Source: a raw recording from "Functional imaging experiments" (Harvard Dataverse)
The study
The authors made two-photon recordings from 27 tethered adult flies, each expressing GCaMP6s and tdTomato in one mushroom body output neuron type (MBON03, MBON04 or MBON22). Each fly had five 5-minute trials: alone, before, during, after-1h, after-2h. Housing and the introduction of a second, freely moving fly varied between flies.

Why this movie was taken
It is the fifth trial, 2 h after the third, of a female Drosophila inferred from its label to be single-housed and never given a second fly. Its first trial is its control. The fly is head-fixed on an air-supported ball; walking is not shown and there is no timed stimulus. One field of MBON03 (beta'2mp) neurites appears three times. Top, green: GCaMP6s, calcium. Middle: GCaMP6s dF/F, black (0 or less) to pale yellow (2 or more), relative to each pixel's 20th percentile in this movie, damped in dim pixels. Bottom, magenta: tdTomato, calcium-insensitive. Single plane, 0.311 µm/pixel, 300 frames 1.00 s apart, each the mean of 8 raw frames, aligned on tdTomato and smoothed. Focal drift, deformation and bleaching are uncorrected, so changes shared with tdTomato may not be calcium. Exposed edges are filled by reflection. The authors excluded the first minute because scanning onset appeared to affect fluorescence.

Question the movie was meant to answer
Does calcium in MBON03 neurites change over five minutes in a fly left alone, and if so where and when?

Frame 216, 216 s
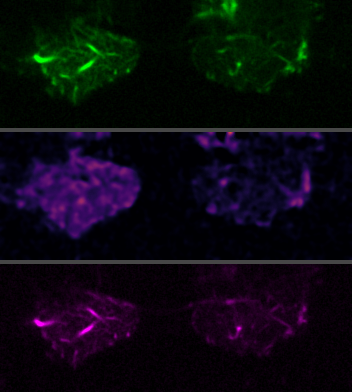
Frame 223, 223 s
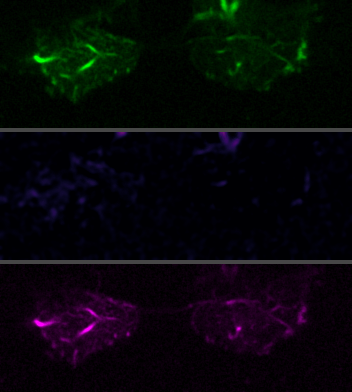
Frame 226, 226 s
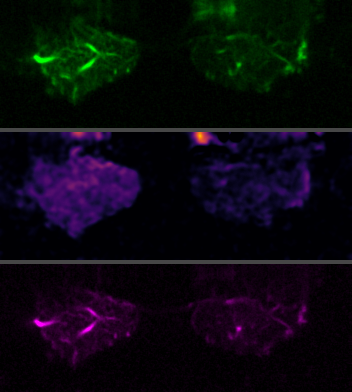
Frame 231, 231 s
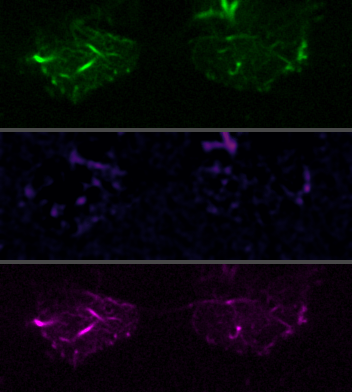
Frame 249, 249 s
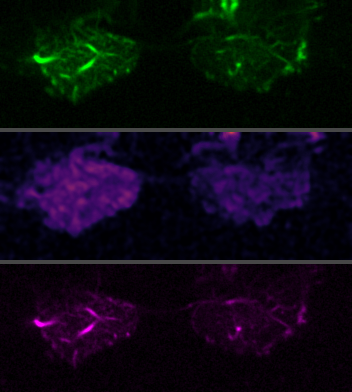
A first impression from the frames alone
Far-arbor calcium rises recur about every 8 to 10 s in the last third of the trial. From the notes and sheets, far-side rises fall near 197, 206, 216, 226, 236, 249, 259, 264, 272, 280 and 288 s. Most intervals are about 8-10 s, with one of about 13 s and one of about 5 s, and low states lie between many of them (192, 223, 231, 256-257, 292 s). The summary calls these irregular bursts, but the spacing hints at a slow rhythm driving one MBON03 cell while its partner is mostly quiet. Sources could be slow Kenyon cell or dopaminergic population rhythm, recurrent feedback with adaptation, or a periodic body movement such as abdominal or proboscis activity. The rises at 206, 264, 281 and 288 s coincide with displaced tdTomato, so a rhythmic movement could produce part of this series. The times were picked by eye, so regularity may be overestimated.

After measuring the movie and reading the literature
Memory-cell calcium bursts shared across hemispheres, no proven rhythm
In one fly left alone, calcium in a memory-output nerve cell rose eleven times in about 90 seconds, but a steady nine-second rhythm was not established, and the matching cell on the other side mostly rose at the same moments with smaller swings.

A steady 8-10 s rhythm was not established, and its cause could not be tested without ball or body traces. All data come from one fly.

MBON03 has one cell per hemisphere, with dendrites in the opposite lobe, so the two meshes are probably two cells. The first reader proposed a slow rhythm driving one of them while its partner is mostly quiet.

The rises are real. All 11 of 11 listed times match a left-mesh rise within 3 s, 0.30-0.62 F0 high, at a mean interval of 8.9 s; only 7 are large. They survive division by tdTomato. Red does rise with green, with a similar ratio in three regions (0.127-0.144), which suggests green leaking into red rather than displacement (inference). A weak fall in sharpness with green (r=-0.32) leaves some focus change possible. Averaging and smoothing would not create rises of several seconds; aliasing in the raw frames was not tested.

Autocorrelation at 8-11 s is 0.11, below the 0.21 noise threshold; the test catches tight clocks (power 0.96-1.00 for CV 0.10 or less) but only 59% at CV 0.20. Evidence the other way is not negligible. The spectrum peaks near 10.8 s (p about 0.05 in the window), and over frames 61-300 interval regularity reaches p=0.002-0.013. That regularity depends on counting small peaks (p=0.445 at the next threshold) and is absent in G/R (p=0.29). Smooth noise with matched autocorrelation gives peaks every 9.0 s, although shot noise gives 13-18 s, so the spacing is only partly explained by event duration.

The partner is not quiet in timing. Left and right correlate at 0.84 with zero lag. With a height measure not biased upward, the right mesh rises at 10 of 11 left peaks, more than any circular shift gives, but prominently at only 6. Its swings are 0.68 of the left and its baseline fell, so it looks dark.

The sharing holds in 5 of 5 trials (r 0.69-0.86; 0.79-0.83 after tdTomato and motion regression). The 8-10 s rhythm appears in 0 of 4 other trials in these frames, and in 1 of 4 ("during", p=0.007) if any window is allowed.

I favour irregular shared bursts (70%), with a loose, wandering rhythm as a serious rival (22%). Walking-linked input is plausible because mushroom body dopamine neurons follow walking, but untested. The nearest opened paper reports slow calcium oscillations in MP1 dopamine neurons (PMC5919781); shared MBON03 bursts are a further case of spontaneous slow activity in this circuit. The source paper was not found.

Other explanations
1. A loose, changing slow rhythm of about 10-20 s, about 22%. For: interval CV in frames 61-300 of this trial p=0.002-0.013 at the lowest threshold; "during" lag 8-11 p=0.007 after window choice; after-1h left 19-20 s p=0.007/0.005; first trial 16.2 s spectral p below 1/400; "during" right 24 s p=0.007/0.005; right-mesh CV p=0.007-0.028 in after-1h and 0.02-0.028 in the first trial at some thresholds; pooled left CV p=0.04/0.0009 at the lowest threshold. Against: pooled left values become 0.39/0.08 and 0.42/0.13 at higher thresholds; lags disagree between trials; many statistics tried.
2. Brain movement or focus change producing the green signal, about 5%. For: red follows green (r=0.81); regressing red and motion removes the rebound (p=0.17); sharpness falls with green (r=-0.32). Against: the dR map follows the dG map (beta 0.87, 0.74, 0.85) with dR/dG 0.127-0.144 in three regions, as green leaking into red would (inference; raw correlation in the meshes is only 0.54 and 0.40); left-right correlation survives red and motion regression. Movement driving real calcium is a different matter and untested.
3. A one-sided rhythm in one cell, under 3%: right rises at 10 of 11 left peaks. A left-biased amplitude in this window is real; 5 of 11 left peaks have no prominent right peak.

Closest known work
PMC5919781 (passages opened), the nearest: slow calcium oscillations in MP1 dopamine neurons, stronger after spaced training, with variable spontaneous activity in naive flies. Same: slow spontaneous calcium in a mushroom body circuit neuron of living flies. Differs: a dopamine neuron of the peduncle/heel, training-dependent, spectra across animals. Left as new: irregular left-right shared MBON03 bursts without a stimulus, in one fly.
PMC10168698 (passages opened): dopamine neurons of the mushroom body correlate with walking bouts; behaviour-related activity in most brain regions. A candidate shared drive; no MBON03 rhythm in the passages read.
PMC6395010 (passages opened): dopamine-neuron activity rises with walking; antennal lobe/lateral horn oscillations at 1.6 Hz, another time scale.
PMC4273437 (passages opened): one MBON-beta'2mp per hemisphere, dendrites in the contralateral lobe; anatomy only. It also reports extra MBON types with some drivers/reporters, so the labelling here is taken from the record.
PMC4416108 (passages opened): M4/6 odour responses; no passage on oscillation found.
PMC4637407 (passages opened): beta'2mp group is wake-promoting; no oscillation passage found.
PMC5465319 (opened): only cites Placais 2012, which was not opened.

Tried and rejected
Duplicate frames: none; saturation 0.1%, trunks masked. AR1 nulls were judged too rough for a calcium indicator, so two-pole and shot-noise nulls were added; both kinds of result are reported. My min-based right-mesh height was withdrawn as positive by construction and replaced. Welch coherence had too few segments and is not used. Phase-randomised surrogates keep the autocorrelation under test, so were not used. My claim that peak spacing alone explains 9 s is narrowed: two-pole noise gives 9.0 s, shot noise 13-18 s. Averaging 8 raw frames to 1 s and smoothing cannot by themselves make rises of several seconds, but aliasing of a fast movement was not tested on raw data; a single plane can add focus changes. Treadmill and behaviour data were not available.

